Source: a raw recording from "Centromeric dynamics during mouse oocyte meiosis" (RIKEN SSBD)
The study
Time-lapses of mouse oocytes in meiosis, concerning SUMO, PIAS ligases, Sgo2 and PP2A at centromeres, and centromeric cohesion.

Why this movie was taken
It is one of several recordings of oocytes expressing mNeonGreen-PIAS(dn)-Rec8f-CENP-C, dominant-negative PIAS tethered to kinetochores through what is, by its name, a cleavable Rec8 fragment. A companion set uses a version named non-cleavable (nc). Nobody chose this recording for what it shows, so it may be uneventful. Left panel: fluorescence, with the fusion in green and H2B-mCherry (chromosomes) in magenta, as a maximum projection of 10 planes 2.6 µm apart. Right panel: transmitted light, middle plane only. The field is 30 µm (0.119 µm per pixel). There are 161 frames about 5.86 min apart, from 0 to 937.1 min; 3 are missing and black. The stage at the first frame is not recorded. Jumps of the whole field are probably microscope re-centring. Images are smoothed, gamma 0.8, with one fixed contrast per channel for this movie alone, so a weak channel may show mostly background. Bleaching is uncorrected.

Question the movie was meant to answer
Where and when is the tethered fusion visible, and how do the chromosomes behave over the recording in an oocyte expressing it?

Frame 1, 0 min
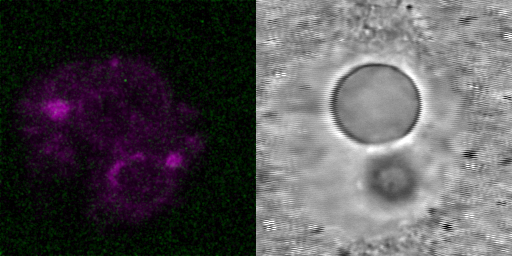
The oocyte is still arrested in prophase of meiosis I, with its nucleus, the germinal vesicle, intact. Smooth nucleoplasm about 20 µm across excludes the granular cytoplasm, and a nucleolus roughly 10 µm wide sits beside a smaller, out-of-focus one. H2B-mCherry is weak and spread through the nucleus, concentrating in a few clumps, probably chromocentres of pericentromeric heterochromatin, and in a partial rim around the smaller nucleolus. The chromosomes have therefore not condensed into separate bivalents.

Normally, CDK1 activation breaks down this nucleus, bivalents condense and a spindle aligns them. Separase then cleaves Rec8 cohesin along the arms at anaphase I, while Sgo2 and PP2A keep centromeric Rec8 dephosphorylated and uncut, holding sister chromatids together until meiosis II.

The experiment asks what SUMO ligation by PIAS contributes at centromeres. CENP-C should carry dominant-negative PIAS to kinetochores; the Rec8 fragment, if separase cuts it, would release the PIAS part and its mNeonGreen, presumably around anaphase I. No centromeric mNeonGreen rises above the noise yet, and the isolated speck is no firm evidence of it. The fusion may be scarce, still accumulating or too dim for this contrast, so its absence cannot be concluded.

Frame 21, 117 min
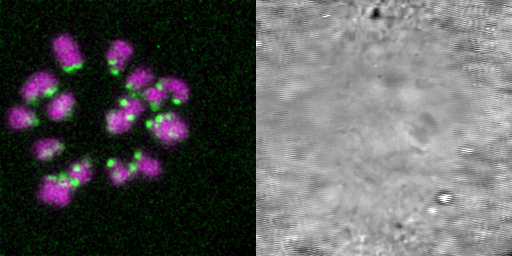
The oocyte has resumed meiosis and entered prometaphase I. H2B-mCherry chromatin was already condensing into threads at 41–47 min, while the nucleoli were still present; by 53 min the nucleoli had gone and the germinal vesicle had broken down, as CDK1 activation normally brings about. The chromatin then drew together into a lumpy mass, which resolved into compact bodies, probably bivalents, some still touching or overlapping in projection.

The fusion was undetected on chromatin at 53 min, faint at 59 min and in bright foci by 64 min, so CENP-C does deliver it to centromeres. Before breakdown the weak mNeonGreen-channel signal was lower in the nucleus than in the cytoplasm. With this abrupt arrival, that best fits cytoplasmic fusion gaining access when the envelope opened, although autofluorescence could contribute to the haze and stronger CENP-C binding or continuing synthesis could add to the rise. Persistent mNeonGreen is consistent with an uncut Rec8 linker.

Between 100 and 117 min the clusters opened into a loose ring, many centromeres facing inward and arms outward. In other mouse oocytes, chromosomes move along the surface of a spherical spindle to the rim of its future equator, forming a belt (PMC12457643); here the spindle is unlabelled, so this is inferred. Tethered dominant-negative PIAS has not visibly blocked condensation or this early individualisation.

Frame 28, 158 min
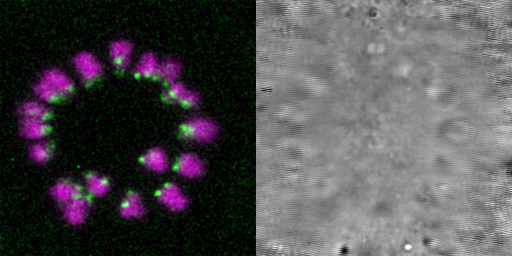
The bivalents have completed a prometaphase belt. Around 129 min, several chromosomes still lay inside the loose ring. By 146 min nearly all had moved outward to its rim, leaving a cleared centre roughly 15 µm wide. From then on the ring changed little, with a couple of bivalents lagging slightly inside it.

Almost every bivalent now points its fusion-marked centromeres inward and its arms outward. In other mouse oocytes this pattern arises as chromosome arms are pushed to the surface of the microtubule mass while kinetochores make lateral contacts with it. The same probably holds here, with the belt seen roughly along the future spindle axis, though the spindle is unlabelled. Many bivalents carry two foci side by side within the plane of the ring, so their homologs are probably not yet pulled toward opposite poles along that axis.

Centromeric mNeonGreen persists, as expected if the Rec8 linker remains uncut before anaphase. Tethered dominant-negative PIAS has not visibly prevented belt formation.

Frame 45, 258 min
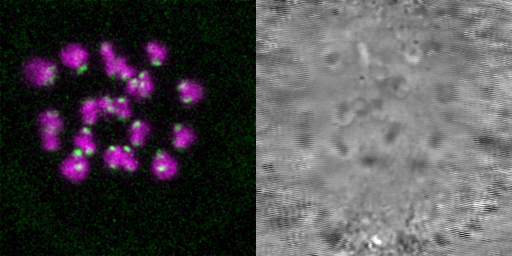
The bivalents have left the prometaphase belt and are probably moving from lateral contacts to end-on attachments, with some homologs now under tension. The belt only deformed until about 211 min. By 223 min the first bivalents had entered its centre, and by 258 min an inner group filled much of that space. Inner and outer bivalents can both be matched to faint bodies in the transmitted-light plane, so the inner ones are probably not just projected from far along the spindle.

Centromeres no longer all face inward. At 240 min several bivalents were elongated with mNeonGreen foci at opposite ends, several along a roughly shared direction, suggesting early biorientation on a spindle forming in or tilting into view. Orientations were mixed again at 258 min, fitting unstable attachments being corrected, as in other mouse oocytes, or a rotating spindle.

No homologs have separated, and the foci persist, consistent with uncut linker before anaphase I.

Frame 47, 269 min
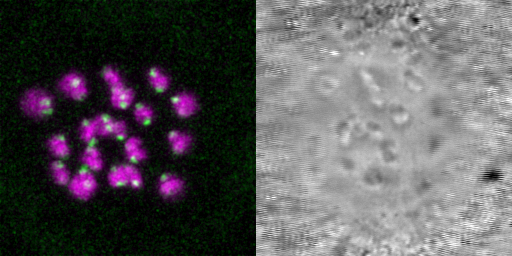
The bivalents are still in prometaphase I, with kinetochores repeatedly changing position in what is probably a search for stable biorientation. The overall layout is preserved: an outer group surrounds an inner ring with a small cleared centre. Individual bivalents, however, turn or deform within one or two intervals. One with clustered fusion-marked centromeres in a crowded group stretched by 264 min, and by 269 min lay apart with mNeonGreen at opposite ends. Another, marked at one end until 264 min, now also shows both ends marked.

These two, and a few inner bivalents, share a roughly similar slant, so some homologs may again be under opposing spindle pull. The lack of uniform alignment and of a plate fits continuing attachment correction, though tumbling could also shift foci in projection.

An elongated outer body resolved into two, each with its own foci. With roughly 20 bodies in total, the mouse bivalent number, these are probably touching bivalents parting rather than homologs separating.

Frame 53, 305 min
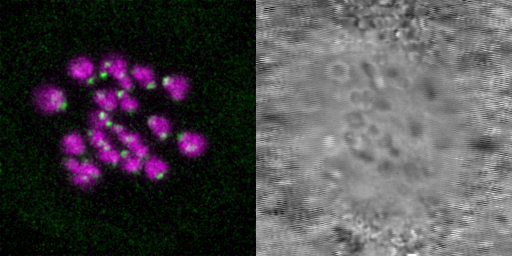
The oocyte is still in prometaphase I, but more of its bivalents now appear to be under opposing pulls along one common axis. The small cleared centre closed as the inner bivalents drew together, first into two converging rows by about 281 min and then into closely packed, slanting rows by 305 min. From about 287 min, many inner and outer bivalents were elongated along a similar slant, several with fusion-marked centromeres at opposite ends. Because this shared direction persisted over several intervals, it strengthens the case for biorientation on a spindle lying partly in the imaging plane and makes independent tumbling less likely.

Alignment remains incomplete. Some neighbours still shift or turn, a few keep their visible foci on one side, and the group spans roughly 20 µm without forming a plate. Attachment correction and congression are therefore probably continuing.

Centromeric mNeonGreen persists and no homologs have clearly separated, again consistent with uncut linker. Tethered dominant-negative PIAS has not visibly prevented this apparent stretching.

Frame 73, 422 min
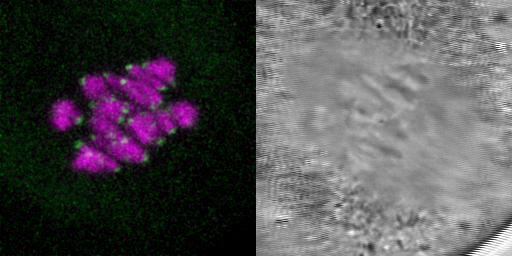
The oocyte's bivalents have congressed into a broad, uneven plate, so it is probably in late prometaphase I, close to metaphase. The inner rows drew together by about 346 min and most gaps closed by 363 min. By 381 min most chromosomes formed a slanting band, which later shifted without clearly tightening.

Many bivalents now stretch across this band, with fusion-marked centromeres on opposite flanks and chromatin between them. This is good evidence for widespread biorientation, with kinetochores pulled toward opposite poles while arm cohesion and chiasmata resist. Parallel streaks in transmitted light share this axis. Correction continues: a lower outlier, still apart at 404 min, appears by 422 min as a stretched bivalent with both ends marked. At least one other remains outside, its visible centromere facing the plate.

Centromeric mNeonGreen looks weaker, but bleaching or smaller, dispersed foci could explain this. Without homolog separation, it gives no firm sign of separase cutting the linker. Tethered dominant-negative PIAS has not visibly prevented congression.

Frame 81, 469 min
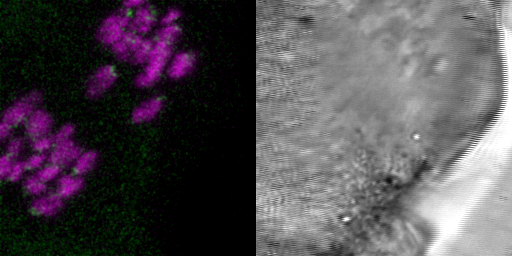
The oocyte has entered anaphase I: homologs have separated into two groups about 18 µm apart, as expected once separase cuts arm cohesin. Alignment was incomplete until then. One bivalent never joined the plate, and another, stretched along the plate's edge at 428–433 min, had slipped away by 445 min; both still lay outside at 457 min. The checkpoint in other mouse oocytes also responds only weakly to a few misaligned bivalents (PMC3898714). The stretch axis turned progressively, probably with the spindle. By 463 min the bivalents had loosened into slender bodies with streaked mNeonGreen foci, possibly early separation, because 18 µm would be fast for one 6-min interval.

Two chromosomes now trail the group nearer the surface, their visible foci leading toward it, so they are probably being pulled that way as laggards. They may be homologs of the two unaligned bivalents, which lay on the opposite, inner side, but they were not followed through. The leading group lies in a smooth surface bulge bordered by an indentation, probably the forming first polar body.

Centromeric mNeonGreen has weakened by about a quarter since 457 min, but H2B-mCherry has dimmed nearly as much, so depth or spreading could explain it and no specific loss of fusion is yet evident. Tethered dominant-negative PIAS has not blocked homolog separation.

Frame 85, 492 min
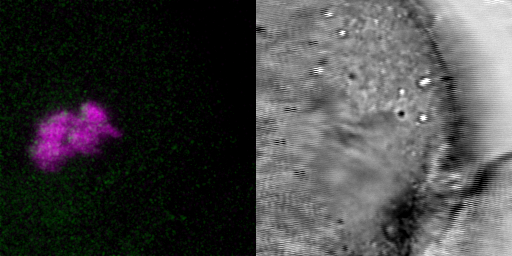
The oocyte is completing meiosis I, extruding one set of homologs into the first polar body while keeping the other. The bulge rounded up against a dark cleft by 474 min, with the outer chromosomes inside it. The groups moved at least 25 µm apart by 486 min, after which the polar-body set left the field. Their axis swung by roughly 90° together with the bulge, so the oocyte probably turned as a whole. The former laggards stayed with the outer group, so they were probably recovered rather than left in the oocyte.

The retained chromosomes bunched from distinct bodies into a lumpy mass about 10 µm wide, with no visible nucleus. Streaks running from it toward the cleft are probably central-spindle microtubules being squeezed by an actomyosin ring, though whether abscission is complete cannot be judged.

Centromeric mNeonGreen fell to roughly half between 469 and 474 min, more than H2B-mCherry did, and the scattered foci stayed weak, just above background, through 492 min. Separase releasing the PIAS part would produce such a drop. However, in two oocytes expressing the non-cleavable version the foci also fell by a third to a half around anaphase I, so chromosome depth, crowding or smaller kinetochore foci may account for much of it.

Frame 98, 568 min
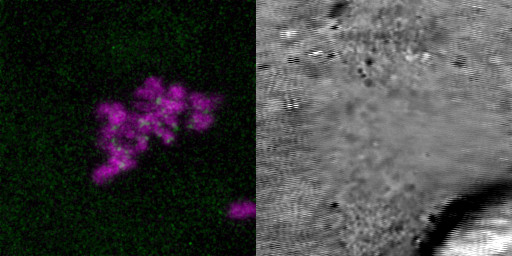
The oocyte has passed from meiosis I toward meiosis II without visibly rebuilding a nucleus, and its retained chromosomes are probably in prometaphase II. They were most compact at about 500 min, in a mass roughly 8 µm wide. Individual bodies became distinct by 527–545 min, then opened into an arc by 556 min and an irregular cluster about 15 µm across by 568 min. A smooth, granule-poor zone beside them probably contains the reorganising, unlabelled spindle.

The fusion is clearly visible at centromeres again, with foci strengthening from 504–510 min to about 533 min, when they reach less than half their early prometaphase I brightness; they have weakened somewhat since. The recovery began while the chromosomes were still tightly bunched, so opening of the mass cannot explain its start. It fits new, intact fusion loading: in mouse oocytes separase is active only briefly at anaphase I and is then inhibited again (PMC12436617). Two oocytes with the non-cleavable version also regained their foci at this stage, however, so recovery from an optical or kinetochore-size effect remains possible.

A compact chromatin body appears beyond the now continuous oocyte edge, probably in the polar body. Sister chromatids cannot be resolved, but no wholesale scattering signals lost cohesion.

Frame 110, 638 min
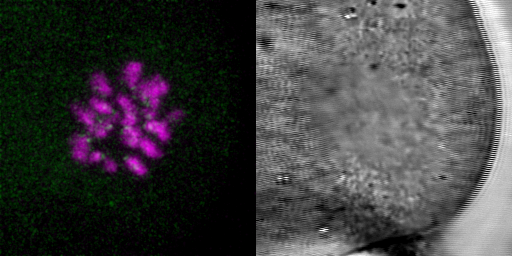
The oocyte remains in meiosis II, with its retained chromosomes probably still in prometaphase II or on a plate seen face-on. The irregular cluster first stretched to about 20 µm across by 580 min, then gathered from 592 min. At least two bodies lay beyond the group along the streaked zone, toward one probable spindle pole, at 597 min. At 603 min the larger of them lay nearly 3 µm clear, with its mNeonGreen focus facing the group. It had reached the group by 609 min, probably through kinetochore-led congression, while a smaller, fainter body still lay outside at 615–621 min. The chromosomes now form a rounded, open group about 13 µm wide, with many bodies distinct.

Fine streaks in the granule-poor zone at 592–603 min are probably spindle microtubules. Their later loss and the zone's rounder outline fit a spindle turning end-on. However, many chromosomes still share a slant, so a tilted spindle with incomplete alignment is equally possible.

Weak centromeric foci persist, showing no new sign of linker cleavage. The bodies remain roughly 20 rather than scattering as chromatids, suggesting that sister cohesion largely survives despite tethered dominant-negative PIAS, although individual chromatids are unresolved.

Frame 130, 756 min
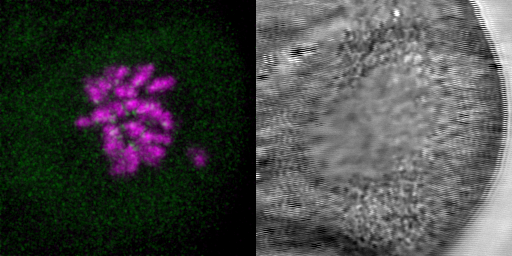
The oocyte remains in meiosis II and has still not formed a tight plate. By 656 min the chromosomes had spread into a rosette of about 20 distinct bodies, many with fusion-marked centromeres inward and arms outward. The granule-poor zone was then nearly round, so the spindle was probably seen close to end-on. From about 715 min the zone lengthened and became streaked, while chromosomes crowded into rows with a partly shared slant, probably as the spindle tilted.

Small bodies keep appearing at changing edges of the group from 679 min. Two lie apart together at 732 min, three project or lie apart at 750 min, and at 756 min one lies about 2 µm clear, so more than one chromosome is poorly held. The isolated ones carry roughly half the H2B-mCherry signal of an average body in the group. That is what a single chromatid would show, but a small chromosome still paired with its sister, or greater depth, would do the same. Sister cohesion otherwise shows no general collapse.

Weak centromeric mNeonGreen persists, without anaphase II. The cytoplasmic haze has roughly doubled since about 570 min, probably accumulating fusion; it also grew in one oocyte with the non-cleavable version, so it need not be a cleavage product. In sampled frames, two other oocytes expressing this fusion formed similar rosettes with far fewer outlying bodies, so these outliers are not a constant effect of it.

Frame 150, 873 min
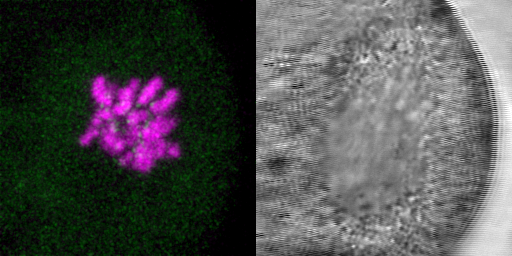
The oocyte remains in meiosis II, still without a tight plate or anaphase II, and small chromatin bodies keep failing to settle. At 773 min one lies about 4 µm clear of the nearest chromosomes. Single small bodies lie at other edges at 797 and 832 min, while two project side by side at 814 min. One sits nearly 3 µm clear at 838 min, and one approaches and touches the group between 849 and 855 min. From 861 to 873 min no separate outlier remains, so they have probably joined or overlap the group. Identity cannot be followed between frames, but such repeated excursions show wandering rather than steady congression, as expected for single chromatids or poorly attached sister pairs; centromere marking is too weak to decide.

Around 814 min the other chromosomes form a broad band across the long axis of the streaked, granule-poor zone, resembling a loose plate on a tilted spindle. By 873 min arms radiate around a small gap again, probably because the spindle has turned.

Weak centromeric mNeonGreen argues against widespread linker cleavage, and the lack of scattered chromatids argues against widespread cohesion loss.

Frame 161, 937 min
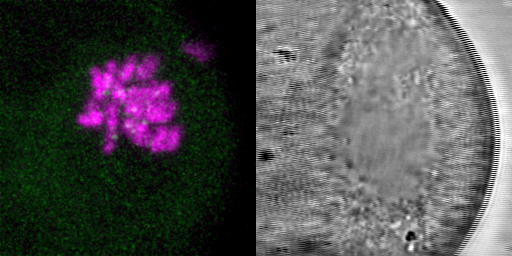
The oocyte ends the recording still in meiosis II, with no tight plate and no anaphase II. Between 902 and 925 min its chromosomes crowded into a broad, slanting group across the elongated, streaked granule-poor zone, but by 937 min gaps had reopened between clusters, probably through spindle tilt and continuing chromosome movement. Mouse oocytes normally arrest here through Emi2, so the delay alone does not implicate the fusion. Yet in other mouse oocytes prometaphase II congression takes only about 70 min (PMC6680117), far less than the nearly 7 h since these chromosomes individualised.

Two small bodies project from the group at 884 and 896 min and lie at its edge at 902 min. From 920 min one emerges at the side facing the cortex, stands clear by 925–931 min and, judging by its steady size and direction, is probably the same body that reaches the cortical region by 937 min, about 3 µm from the group. It is probably a displaced chromosome or single chromatid, although polar-body chromatin entering the projected depth cannot be excluded.

Weak centromeric mNeonGreen again argues against widespread linker cleavage, and the absence of wholesale scattering argues against widespread cohesion loss. Local loss remains possible.

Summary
Oocyte chromosomes are held by cohesin and pulled by kinetochores; separase cuts arm cohesin at anaphase I, while centromeric cohesin must survive until meiosis II. This oocyte's nucleoli were still present at 47 min and its germinal vesicle had broken down by 53 min. H2B-mCherry chromatin condensed into bivalents, which formed a belt with inward-facing centromeres by 146 min. From 223 min bivalents moved inward and repeatedly reoriented. By 422 min many stretched across a broad plate, their fusion-marked centromeres on opposite flanks, indicating widespread biorientation on an unlabelled spindle. Two bivalents still lay outside at 457 min. Homologs had separated by 469 min, with two laggards that later stayed with the outer set. One set was being extruded in what is probably the first polar body by 492 min. The retained chromosomes bunched without visibly rebuilding a nucleus, then separated into distinct bodies from 527 min. They remained in meiosis II until 937 min, alternating between rosettes and loose bands, while small bodies repeatedly strayed from the group, without a clear tight plate, anaphase II or wholesale scattering.

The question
The movie answers partly. The fusion was undetected at centromeres until 53 min, faint at 59 min and in bright foci from 64 min through prometaphase I. Foci roughly halved between 258 and 457 min, before anaphase. They fell by about half again between 469 and 474 min, stayed weak to 492 min, strengthened from 504–510 min to 533 min and then persisted weakly to the end. This fits separase cutting the linker and intact fusion reloading. However, foci also dipped and recovered around anaphase I in two oocytes with the non-cleavable version, so the timing is not evidence specific to cleavage; bleaching, depth and crowding contribute.

Chromosomes condensed, bioriented and separated as homologs, so the tethered fusion did not block meiosis I. In meiosis II, about 20 bodies mostly stayed together, arguing against widespread cohesion loss, although local loss and poor alignment remain possible. Two other oocytes with this fusion formed similar meiosis II rosettes, but without fusion-free controls the movies cannot show what the fusion changed.

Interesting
1. Homologs separated within about 12 min of two bodies lying outside the plate (457–469 min), and two chromosomes then lagged. The spindle checkpoint may have tolerated incomplete alignment; in other mouse oocytes it responds weakly to a few misaligned chromosomes (PMC3898714). The laggards may be homologs of those bivalents. Confidence is high for the outliers and low for the cause and the link. Test with Mad2 imaging, labelled microtubules, faster sampling and control oocytes.

2. Small chromatin bodies, two or three at once at 732–750, 814 and 884–902 min, repeatedly left the meiosis II group, and one neared the cortex by 937 min. The isolated ones carried about half the average H2B signal, fitting single chromatids or small, poorly attached sister pairs. Such bodies were rare in sampled frames of two other oocytes with this fusion. Confidence is high for unstable alignment of a few bodies and low for chromatids; the missing tight plate may be a viewing-angle effect. Test with centromere-stained spreads, labelled tubulin and a CENP-C tether lacking mutant PIAS.

3. Centromeric foci began to recover at 504–510 min while chromosomes were still bunched, and a cytoplasmic mNeonGreen haze grew later. New fusion may load after separase is inhibited again, potentially restoring PIAS inhibition at centromeres. Confidence is high for the return and low for replacement of cleaved molecules, because non-cleavable foci also recovered and haze grew in one such oocyte. Test with separase inhibition, translation block or photobleaching, and a second tag on the CENP-C side.

